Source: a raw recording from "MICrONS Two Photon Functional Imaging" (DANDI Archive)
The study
Excitatory neurons in about a cubic millimetre of one mouse's visual cortex, at the junction of the primary visual area and three higher visual areas, were imaged over several days with a two-photon mesoscope. The same tissue was later reconstructed by electron microscopy, to ask how visual responses relate to synaptic wiring.

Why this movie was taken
It is one of many routine recordings, not chosen for what it shows, and may be uneventful. The male mouse (P75-81), awake and head-fixed on a treadmill, expresses GCaMP6 in excitatory neurons (brighter as calcium rises with firing). One panel, grey fluorescence: a single plane 530 µm deep, 1100 x 620 µm, 2.5 µm per pixel. 188 frames cover 0 to 59.38 s, about 0.32 s apart, each averaging 2 raw frames, with 0.6 px smoothing, one fixed contrast and gamma 0.8; no motion or bleaching correction was added. Screen: sports video to 3.7 s and 3.8-13.7 s; film excerpt 13.8-23.8 s; rendered 3D scene 23.9-33.9 s; film excerpt 34.0-43.9 s; sports video 44.0-54.0 s and from 54.1 s. Treadmill speed is about zero throughout; pupil radius varies between 23 and 63 camera pixels (3 s means). The picture may be rotated or mirrored; area borders are not marked.

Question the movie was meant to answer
Which neurons in this plane change in brightness, when, and does this relate to the screen clips or the pupil?

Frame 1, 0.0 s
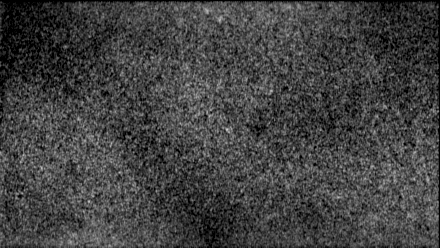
This plane cuts through deep visual cortex, 530 µm down and probably in layer 5, where excitatory pyramidal neurons sit among dendrites and axons from many other cells. These neurons combine input from the thalamus, other layers and neighbouring cortical areas, and in other work many layer 5 cells send the result to other cortical areas or to subcortical targets. When a neuron fires, calcium enters through voltage-gated channels and binds GCaMP6, which brightens within a few hundred milliseconds or less and fades more slowly, so a short burst should outlast one frame. The experiment asks which cells respond as sports, film and rendered clips change, and whether arousal, read from the pupil, shifts their activity while the mouse sits still.

At the start, with sports video on screen, no widespread strong firing is evident. Labelled neuropil gives a faint, grainy glow, and photon noise at this depth hides most cell bodies, so silent and weakly active neurons cannot be told apart. One small spot near the centre is slightly brighter and about the size of a soma; it may be an active neuron, but a single frame cannot separate activity from high resting fluorescence or noise. The broad dim patches are probably shadows of overlying blood vessels, rather than inactive tissue.

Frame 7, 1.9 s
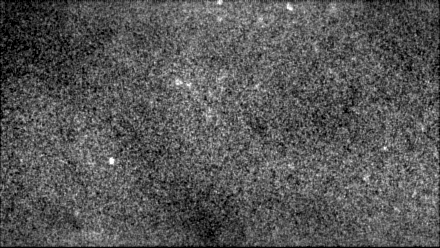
A few scattered neurons start firing about a second into the recording, while most of the plane stays quiet. The clearest is a soma-sized cell toward the lower left. It is only faintly above neuropil through 1.0 s, jumps at 1.3 s and is brighter still at 1.6 and 1.9 s. Because its signal keeps building, it probably fired a burst, each spike admitting calcium before GCaMP6 could release the last. A second cell near the upper edge jumps at the same moment, and a close pair above the centre brightens more weakly from about 1.0 s.

Neuropil also brightens across the whole plane from 1.0 s, consistent with shared input to axons and dendrites that recruits these cells too. The tissue does not slide sideways by more than about 1.5 µm and the cells keep brightening in place, so movement explains this less easily. The sports clip has not changed, so its content, arousal or ongoing cortical activity could be the trigger. The central spot noted at 0.0 s did not persist and was probably noise.

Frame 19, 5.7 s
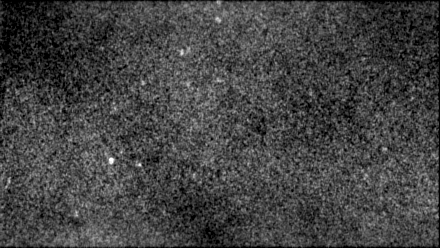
Different neurons now take turns firing, while one stays active throughout. The lower-left cell remains bright from 1.9 to 5.7 s, longer than one short burst should last, so it probably keeps spiking and refilling with calcium. The cell near the upper edge has dimmed by 2.5 s, but two others to its left fire: one at the very margin from 1.9 to 3.8 s, and one just below it that strengthens to a peak at 4.8-5.1 s. A cell above the centre lights up abruptly at 2.5 s and fades by 5.1 s; a cell toward the lower right peaks around 3.5 s, then declines. A small neighbour of the lower-left cell has appeared by 2.9 s and stays, and another spot near the upper middle emerges from 4.4 s.

At the left edge, a thin process roughly 30 µm long brightens by 2.5 s and persists. It is probably a dendrite carrying calcium from back-propagating spikes or local dendritic activity, its soma outside this plane.

Neuropil starts to dim at about 4 s, just after the sports clip changes, but the pupil is also widening (3 s means 42, then 51), so rising arousal could reduce shared input as readily as the new clip. No obvious group of cells switches on with the clip.

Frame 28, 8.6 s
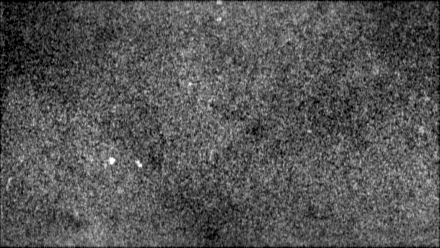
A few neurons carry on firing while the surrounding neuropil dims to a low near 6 s, then brightens across the plane by 8.3-8.6 s. The lower-left cell never fades, which strengthens the case for sustained spiking, though high resting calcium could now contribute. Its small neighbour also stays on at a nearly steady level. The close pair above the centre fades by about 7 s, as expected when firing slows and calcium is pumped out. The cell near the upper edge is brightest around 6.3-6.7 s and then weakens without disappearing.

The neuropil rise comes mid-clip, so the clip change cannot explain it. Vessel shadows keep their contrast and the tissue stays laterally within about 1.5 µm, so a real gain in calcium signal from axons and dendrites is more likely than brain movement; the coarser grain at this time says nothing about the tissue. The pupil stays wide (3 s mean 55), so this brief rise is not a drop in arousal that the pupil shows. New faint spots above the centre and near the right edge appear only at 8.6 s, so they are not yet convincing responses.

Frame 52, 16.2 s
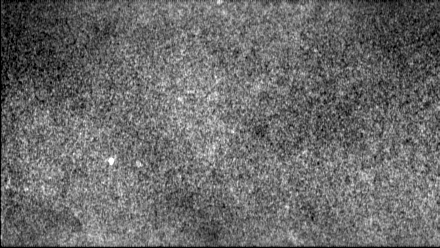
Firing stays sparse, and a few neurons drop in and out around one cell that remains active throughout. The lower-left cell is bright in every frame, across the switch from sports to film at 13.8 s, so its activity is not tied to one clip, but it dims slowly after the switch, as though its firing eases. Its small neighbour weakens by about 10 s, partly recovers by 11-12.4 s, almost vanishes by 14.9 s and returns faintly at 16.2 s, probably from intermittent bursts.

Three other cells fire late in the sports clip. One just below the centre glows from 8.9 to about 13 s, one above the lower-left cell peaks around 11.7 s, and one below and left of the bright pair jumps at 11.1 s, peaks at 12.4-12.7 s and fades over the next few seconds. The spot near the right edge, doubtful at 8.6 s, reappears in the same place at 11-12.7 s and stays faintly visible, so it is probably a real neuron.

Neuropil brightens to 11.7 s, dims by 13.7 s, then climbs steadily once the film has started. Visual drive could contribute, but the pupil is also at its widest (3 s mean 63 at 12-15 s) and then begins to narrow, so falling arousal is an equal candidate. Vessel shadows keep their contrast, so movement is a weak alternative. No group of cells clearly switches on with the film.

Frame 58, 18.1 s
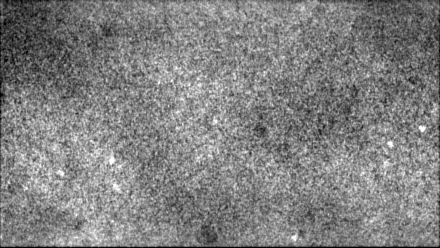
Several scattered neurons light up late in this interval, about four seconds into the film clip, as neuropil brightens across the plane. A cell left of the lower-left neuron builds slowly from about 16.5 s, as calcium would accumulate during spiking. Near the right edge, the neuron that reappeared in the sports clip has stayed faintly visible and becomes bright at 18.1 s, and a second cell about 90 µm from it appears at 17.8 s. A cell at the lower edge and another below the lower-left cell appear within one frame, as a burst could produce with GCaMP6.

The lower-left cell loses about a third of its signal above neuropil between 17.5 s and 18.1 s just as these cells appear, so its firing is probably ending while others are recruited. The dark vessel profiles keep their contrast and the tissue does not slide sideways, so there is no good sign that the focal plane has moved, although a small axial shift cannot be ruled out. A spot below the centre lasts only from 16.5 to 16.8 s. With no clip change here, a new clip cannot be the trigger, but film content could be; so could falling arousal, since the pupil has started to narrow (3 s mean 53, after 63).

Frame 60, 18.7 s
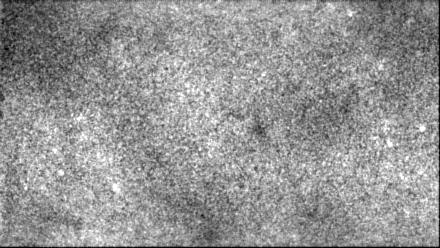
The long-active lower-left neuron is winding down while others take over and neuropil brightens. Its signal above neuropil falls by more than half between 17.5 s and 18.7 s, and the rising glow of axons and dendrites around it hides what is left, so it is hard to see in the last frame. Vessel profiles keep their contrast and the tissue stays in place laterally, so reduced firing and calcium clearance explain this better than a moving focal plane. The lower-edge cell also loses about half its signal after 18.1 s, as a short burst would.

The cell below the lower-left one stays bright through 18.7 s, and the cell to its left remains a clear round soma. A further cell above that one appears at 18.4 s and is still detectable at 18.7 s. The right-edge neuron remains bright throughout, so sustained calcium is plausible there, and its neighbour that appeared at 17.8 s persists. Neuropil rises broadly with no clip change. This is a plane-wide change in calcium signal, although at this depth part of it probably comes from labelled tissue above the plane; shared input or falling arousal could drive it.

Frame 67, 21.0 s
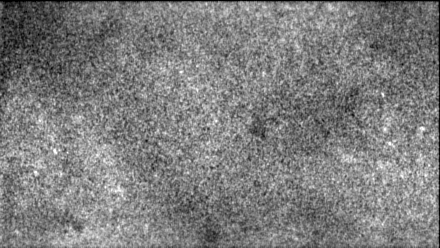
Neuropil activity peaks around 19.1-19.4 s, then falls across most of the plane from 19.7 s, with no clip change. The rise to this peak coincides with a sharp drop in pupil size (3 s means 53, then 29), so the animal is probably passing into a lower-arousal state. In other work, small pupils go with slow, shared fluctuations in cortical neurons (PMC5854659), which would load many axons and dendrites with calcium together. A brighter screen can also shrink the pupil, so light is an alternative. Vessel profiles keep their contrast, so movement is an unlikely cause.

Individual neurons do not all follow the fall. The lower-left cell is visible again at 19.1-20.0 s, then sinks into neuropil from 20.6 s, the end of about 19 s of raised calcium. A cell toward the lower right emerges by 20.3 s, remains at 20.6 s and weakens by 21.0 s, as a short burst followed by calcium clearance would look. A cell just above the centre, faint at 18.7 s, brightens at 20.6 s. The right-edge cell stays lit at a steady level, and so does the cell that appeared at 18.4 s left of the lower-left neuron, as repeated spiking would allow. The cell below the lower-left one weakens.

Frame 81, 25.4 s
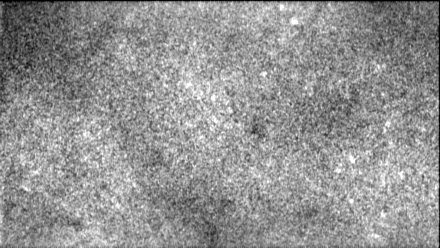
A small group of lower-left neurons fires late in the film excerpt, so the 3D scene starting at 23.9 s did not trigger it. One soma, present at 21.0 s, stays visible through 24.8 s, as repeated spiking or high resting calcium would allow. A neighbour below it appears by 22.9 s, is brightest at 24.1-24.4 s and weakens by 25.4 s, a burst followed by calcium clearance. Another to its right stays weak, with brief rises at 21.6 and 23.8 s.

A neuron near the upper edge also appears by 22.5 s, but stays bright into the new scene. One just above the centre, seen earlier, is clearest at 24.8 s, and a lower-right cell bright at 21.6 s returns at 25.1-25.4 s. These two could be responding to the scene, but both were active before it.

Neuropil holds steady through the clip change and climbs only from 25.1 s, more than a second later. The pupil stays small (3 s means 28, then 26), so this looks more like another slow wave of shared input in a low-arousal state than a response to the cut, though scene content cannot be excluded. Vessel shadows keep their contrast on average, so movement need not be invoked.

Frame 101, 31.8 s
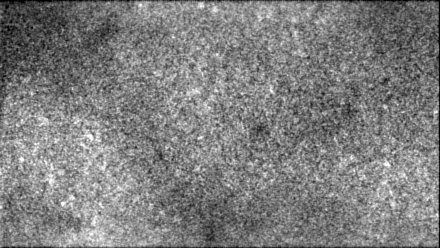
Neurons near the upper edge fire in overlapping turns during the 3D scene, with no clip change to pace them. The one bright at 25.4 s weakens slowly and is faint after 28.6 s. A neighbour to its left appears by 26.0 s, is strongest around 27.0-27.6 s and is nearly lost by 31.8 s, probably a run of spikes followed by calcium clearance. A third, at the edge itself, stays lit from 26.4 s onward. A different cell, just above and right of the centre, emerges by 27.3 s, is clearest at 30.8 s and remains visible at 31.8 s, so it too keeps its calcium up for seconds.

Toward the left edge, one soma glows in place to 31.8 s, as repeated spiking or high resting calcium would allow; a close pair below it stands out at 31.8 s. The lower-right cell that returned at 25.4 s fades over the next few seconds, weakening the case for a scene response.

Neuropil swings in slow waves, with peaks at 25.7, 28.9 and about 30.5 s, and falls by 31.8 s. The pupil is small throughout (3 s means 26 to 23), so the waves probably reflect shared input in a low-arousal state, as slow rhythms do in other work at small pupil sizes (PMC5854659). Vessel contrast shows no matching change, which argues against focal movement.

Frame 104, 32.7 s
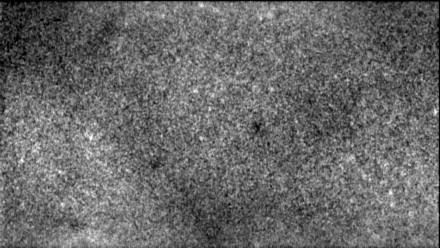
Neuropil signal falls over about a second, most clearly toward the left, while only a few neurons stay bright. The 3D scene is still running, so no clip change explains the fall. The vessel profiles keep the same contrast and the tissue does not slide sideways, so an easing of shared input followed by calcium clearance is the simplest reading. The pupil has been at its smallest (3 s mean 23), so if arousal is turning, neuropil shows it before the pupil does.

A bright soma left of the centre, touching a weaker spot, stays bright from 31.8 to 32.7 s. This could be a run of spikes in two neighbouring neurons or in one cell and its process.

The left-edge soma and one upper-edge cell remain visible throughout, as sustained calcium would allow. Of the close pair seen at 31.8 s, one member is lost by 32.1 s, faster than GCaMP6 normally fades, so it was more likely noise than a firing event; the other is still just visible.

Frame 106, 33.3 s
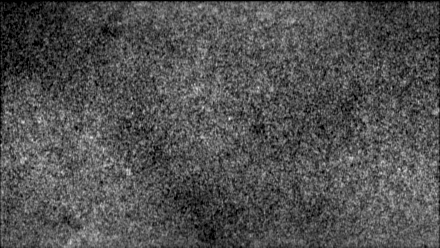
The fading neuropil signal now dims across the plane, while most bright somata persist above it. Over the last one and a half seconds the glow of axons and dendrites has fallen by about a third from its level in the 3D scene, which fits shared input easing off and calcium being cleared. The dark vessel profiles keep their contrast, so the plane has probably not moved; somata dip in the noisier frame at 33.0 s and most return at 33.3 s. The 3D scene still has about half a second to run, so no clip change is involved.

The right-edge cell shows this: bright at 32.7 s, weak at 33.0 s and back at 33.3 s. The upper-edge cell weakens slowly, and the left-edge soma is still lit. Left of the centre, a bright spot persists but is weaker, compatible with calcium clearance. A spot right of the lower-left neurons appears only at 33.3 s, so it is not yet a convincing response.

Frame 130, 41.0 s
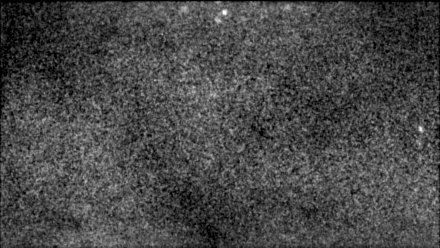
Three neurons light up close together early in the new film excerpt, the nearest thing so far to a response to a clip change, but the mouse is becoming more aroused at the same time. The left member of a close pair near the upper edge brightens at 34.6-34.9 s, under a second into the clip; its partner and a cell near the right edge follow at 35.6 s. All three remain bright to 41.0 s, longer than one short burst should last, so repeated spiking is likely. The pupil widens over this period (3 s means 31, 43, 48), so arousal could recruit them as readily as the film. The pair's left member and the right-side cell dim together at 38.4 s and partly recover by 39.7 s, as shared input could produce.

More cells follow without a clip change: one above the centre from 35.9 s, a soma just below the right-edge cell, faint from 37.5 s, and an upper-edge cell from 38.4 s. The right-side cell sits about 50 µm from the edge cell last seen at 33.3 s, so it is a different neuron; it lies where a right-edge cell glowed at 18-21 s. The left member of the pair lies where an upper-edge cell glowed in the first ten seconds, so both probably fire again. Neuropil stays dim throughout while these few cells are among the brightest of the recording so far. The left-side spots fade by 34.9 s, so the doubtful spot beside the lower-left neurons gains no support.

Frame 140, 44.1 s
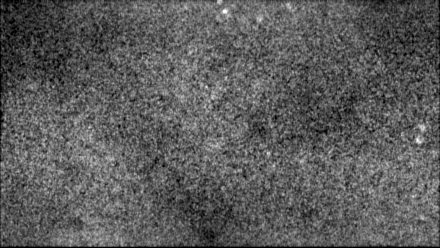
Late in the film excerpt the three cells that lit up together no longer behave as a group. Near the right edge, the original cell is bright at 41.0 s and falls to about half by 42.2 s, while the soma about 30 µm below it strengthens by 41.9 s and stays lit; by 43.8 s the first has brightened again and both glow. Both being visible at once rules out a single cell displaced by motion, and the partial recovery shows two neurons firing with separate rhythms rather than a simple hand-over.

Near the upper edge, the right member of the pair stays bright throughout, as continued spiking would allow, while its partner fades. A neuron to their right peaks around 42.2-42.9 s and weakens over about a second, fitting a short burst and calcium clearance.

Neuropil rises steadily and is brighter by 44.1 s, but the sports clip is only 0.1 s old, too soon to explain this. The pupil is still wide (3 s mean 52), so if arousal is falling, neuropil shows it first; shared input of another kind is possible. Vessel shadows keep their contrast, so movement is unlikely.

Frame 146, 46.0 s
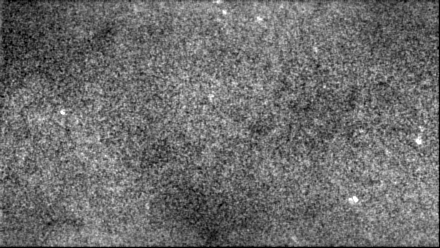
Several scattered neurons begin firing within two seconds of the new sports clip, making them candidate visual responses, but neuropil has been brightening since before the cut. A lower-right cell, barely detectable at 44.5 s, is bright by 44.8 s and holds its level through 46.0 s, as repeated spikes would allow. By then a smaller spot about 12 µm away lies against it, perhaps a neighbour or process; a motion double is unlikely because the right-edge soma stays single. Cells right of the upper centre and toward the left edge emerge by 44.8-45.4 s and persist, arguing against noise. Their staggered starts suggest individual inputs rather than one shared burst, but one clip onset cannot exclude arousal.

Neurons already active diverge. Of the right-edge pair, the original cell is bright to about 45 s, then fades by 46.0 s while its neighbour stays bright. Near the upper edge, the long-active cell dims slowly as one to its right becomes clearer.

Neuropil keeps rising smoothly across the clip change, so the cut did not start it. The pupil begins to narrow here, so a slide toward lower arousal is a plausible cause both of the wider glow and of some new cells.

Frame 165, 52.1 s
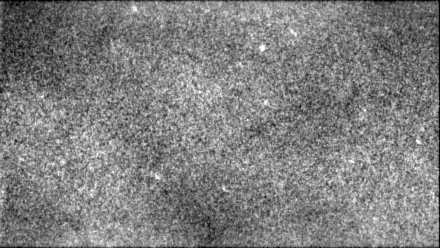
The neurons that joined in early in the sports clip fade slowly while it is still running, and other cells take over. The lower-right cell weakens steadily from about 47 s and is faint by 51-52 s. The left-side soma stays bright through 49.5 s, dims by 50.8 s and is almost lost by 51.1 s. These separate time courses fit each cell's spiking easing off as calcium is cleared. Changing video content, adaptation or arousal could underlie this, so a sustained response to the whole clip looks unlikely. The upper-edge pair also fades, while the right-edge soma dims but persists to 52.1 s.

From about 50 s a new set appears mid-clip. A cell above and right of the centre and another below it brighten from 50.5 s, one below and left of the centre from 49.8 s, and one at the upper edge from 51.4 s; all hold for several frames, so they are probably firing rather than noise. The vessel profiles keep their contrast, arguing against a focal shift.

Neuropil climbs to a plateau by about 47 s, sags around 51 s and rises again at 52.1 s. The pupil shrinks over the same period (3 s means 38, 29, 24), the same pairing of bright neuropil with a small pupil as at 18-33 s.

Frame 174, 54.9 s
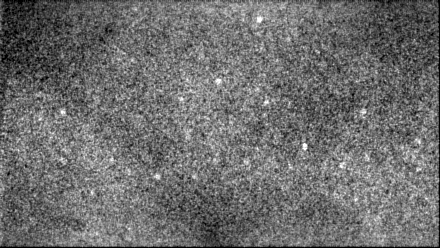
A new set of neurons takes over around the switch between sports clips at 54.1 s, but most of it starts firing beforehand, so the new clip cannot have triggered it. A cell above the centre and one toward the left edge are faint at 53.0 s, clear by 53.3-54.0 s and still bright at 54.9 s, as repeated spiking would allow. A cell below the upper edge is present at 53.3 s, dips at 54.0 s and returns.

Only a lower-right soma tracks the change closely: barely detectable in the frame that spans the cut, it is faint at 54.3 s and bright from 54.6 s. It could be a visual response. The vessel profiles keep their contrast within noise, so an axial shift is a weaker explanation.

The upper-edge spot seen at 52.1 s is brightest at 53.0 s and then declines over about two seconds, as a calcium transient should. The cell above and right of the centre also weakens from 53.0 s. Neuropil peaks at 53.7 s, before the cut, and dims by 54.9 s while these somata stay bright, arguing against a uniform rise in activity.

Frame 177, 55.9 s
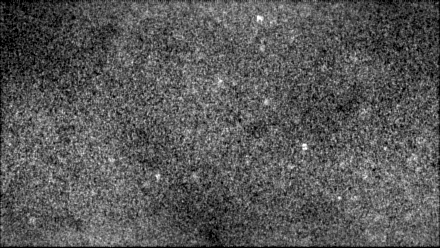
The lower-right neuron that lit up just after the clip change brightens further and keeps its calcium high, as repeated spiking would allow. It peaks around 55.2-55.6 s and is nearly as bright at 55.9 s, in frames where other somata hold or fade, so a shift of the focal plane explains it poorly, although one clip onset still cannot prove a visual response. The upper-edge neuron also brightens over this second, and the cell above the centre stays bright.

Other neurons ease off. The left-side soma fades steadily, from clear at 54.9 s to faint at 55.9 s, as calcium clearance would look. A cell below it, visible on and off through 55.9 s, shows a ring of signal, probably GCaMP6-filled cytoplasm around a dark nucleus.

Neuropil keeps dimming by 55.9 s, so no plane-wide surge accompanies the new clip. The pupil is widening again after its minimum (3 s means 24, then 31), the same pairing of falling neuropil with rising arousal as at 33 s.

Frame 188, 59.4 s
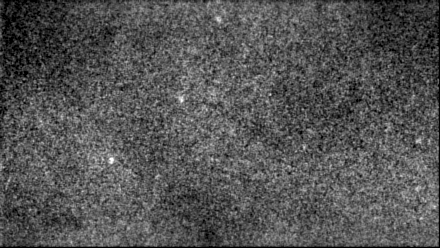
Firing moves to yet another set of neurons while the last sports clip continues, including some that opened the recording. The lower-right cell declines gradually, dipping at 56.5 s and still visible at 59.4 s, so calcium stayed up for several seconds after the clip change. The upper-edge cell fades from 57.2 s as a soma about 100 µm to its left brightens. Both are visible from 56.2 to 58.1 s, so a sideways shift of one cell is ruled out.

A soma at the lower left builds from 56.2 s and remains to the end, in the same place as the cell that was bright for the first 20 s. The thin left-edge process glows from 57.5 s and is faint by 59.4 s, at the position of the dendrite seen early on, and the brightening upper-edge soma sits where a cell was active in the first ten seconds. The right-edge soma that has glowed since 37.5 s strengthens from 57.1 s and stays bright. These old cells return as the pupil widens again (3 s means 31, then 40), as it was widening at the start, so arousal may recruit them.

Neuropil rises slightly to 57.2 s and dims by 58.7 s. Over the minute neuropil was bright when the pupil was small and dim when it was wide, so a pupil link is likely in this recording, while no clip link is established.

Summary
Excitatory neurons deep in visual cortex, probably layer 5, fired sparsely and in overlapping turns. Spikes admit calcium, which brightens GCaMP6 until it is cleared, so repeated firing holds a soma bright for seconds. A lower-left neuron lit up at 1.3 s, stayed active across two clip changes, weakened from about 17 s and was lost by 20.6 s; it returned from 56.2 s, together with a left-edge dendrite and an upper-edge cell that had also glowed early on. Between, other cells took over: upper-edge neurons in overlapping turns (22-32 s), a trio early in the second film excerpt (from 34.6-35.6 s), scattered cells early in the next sports clip (44.5-45.4 s) and a lower-right neuron at the last change (from 54.0-54.6 s). Neuropil, the mesh of axons and dendrites, was dim at 0-15 s, about 1.5 times brighter at 18-32 s with slow waves, dim again at 34-43 s, bright at 46-54 s and dim at the end. This mirrors the pupil, which was wide when neuropil was dim and small when it was bright. Tissue moved sideways by no more than about 1.5 µm and vessel shadows kept their contrast, so movement does not explain these changes, although a small axial drift cannot be excluded. Vessel interiors brightened about three quarters as much as their surroundings, so much of the neuropil signal probably comes from labelled tissue outside the plane.

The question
Which neurons and when: answered for the brighter cells, as listed above. Pupil: probably related. Neuropil brightness and pupil size in 3 s steps correlate at -0.73, and at -0.85 if the pupil is read 3 s later, so neuropil tends to change first. A second recording from the same session shows the same pairing (-0.56 and -0.85), but a third with large pupil swings does not, and one minute holds only about two slow cycles. Somata split: the lower-left cells and some others are bright with a wide pupil, while several upper-edge cells at 22-34 s are active with a small one. Clips: not established. Somatic onsets in the two seconds after a clip change (9) are about as many as expected by chance (8). The best candidates are the trio at 34.6-35.6 s, the cells at 44.5-45.4 s and the lower-right soma at 54 s, but each follows one onset and the pupil was changing too.

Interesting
1. Falling arousal brightens neuropil plane-wide and rising arousal leaves a few very bright somata. In other work, small pupils go with slow shared rhythms and dilation with desynchronised activity (PMC5854659), which fits. Confidence is moderate for the link, low for the cause, since screen brightness also changes the pupil. Compare many recordings with screen luminance included.

2. The lower-left neuron holds high calcium for about 19 s, is silent for over 30 s and returns with the left-edge dendrite as the pupil widens; the two rise and fall closely together (r 0.82). They may share arousal-dependent drive, or belong to one cell, though they lie about 260 µm apart. Trace both in the electron microscopy volume.

3. A right-edge neuron is most active in both film excerpts (bright to about 23 s, and from 35.6 s), though it begins before the first and outlasts the second. It could prefer film features. Confidence is low; repeat each clip many times.

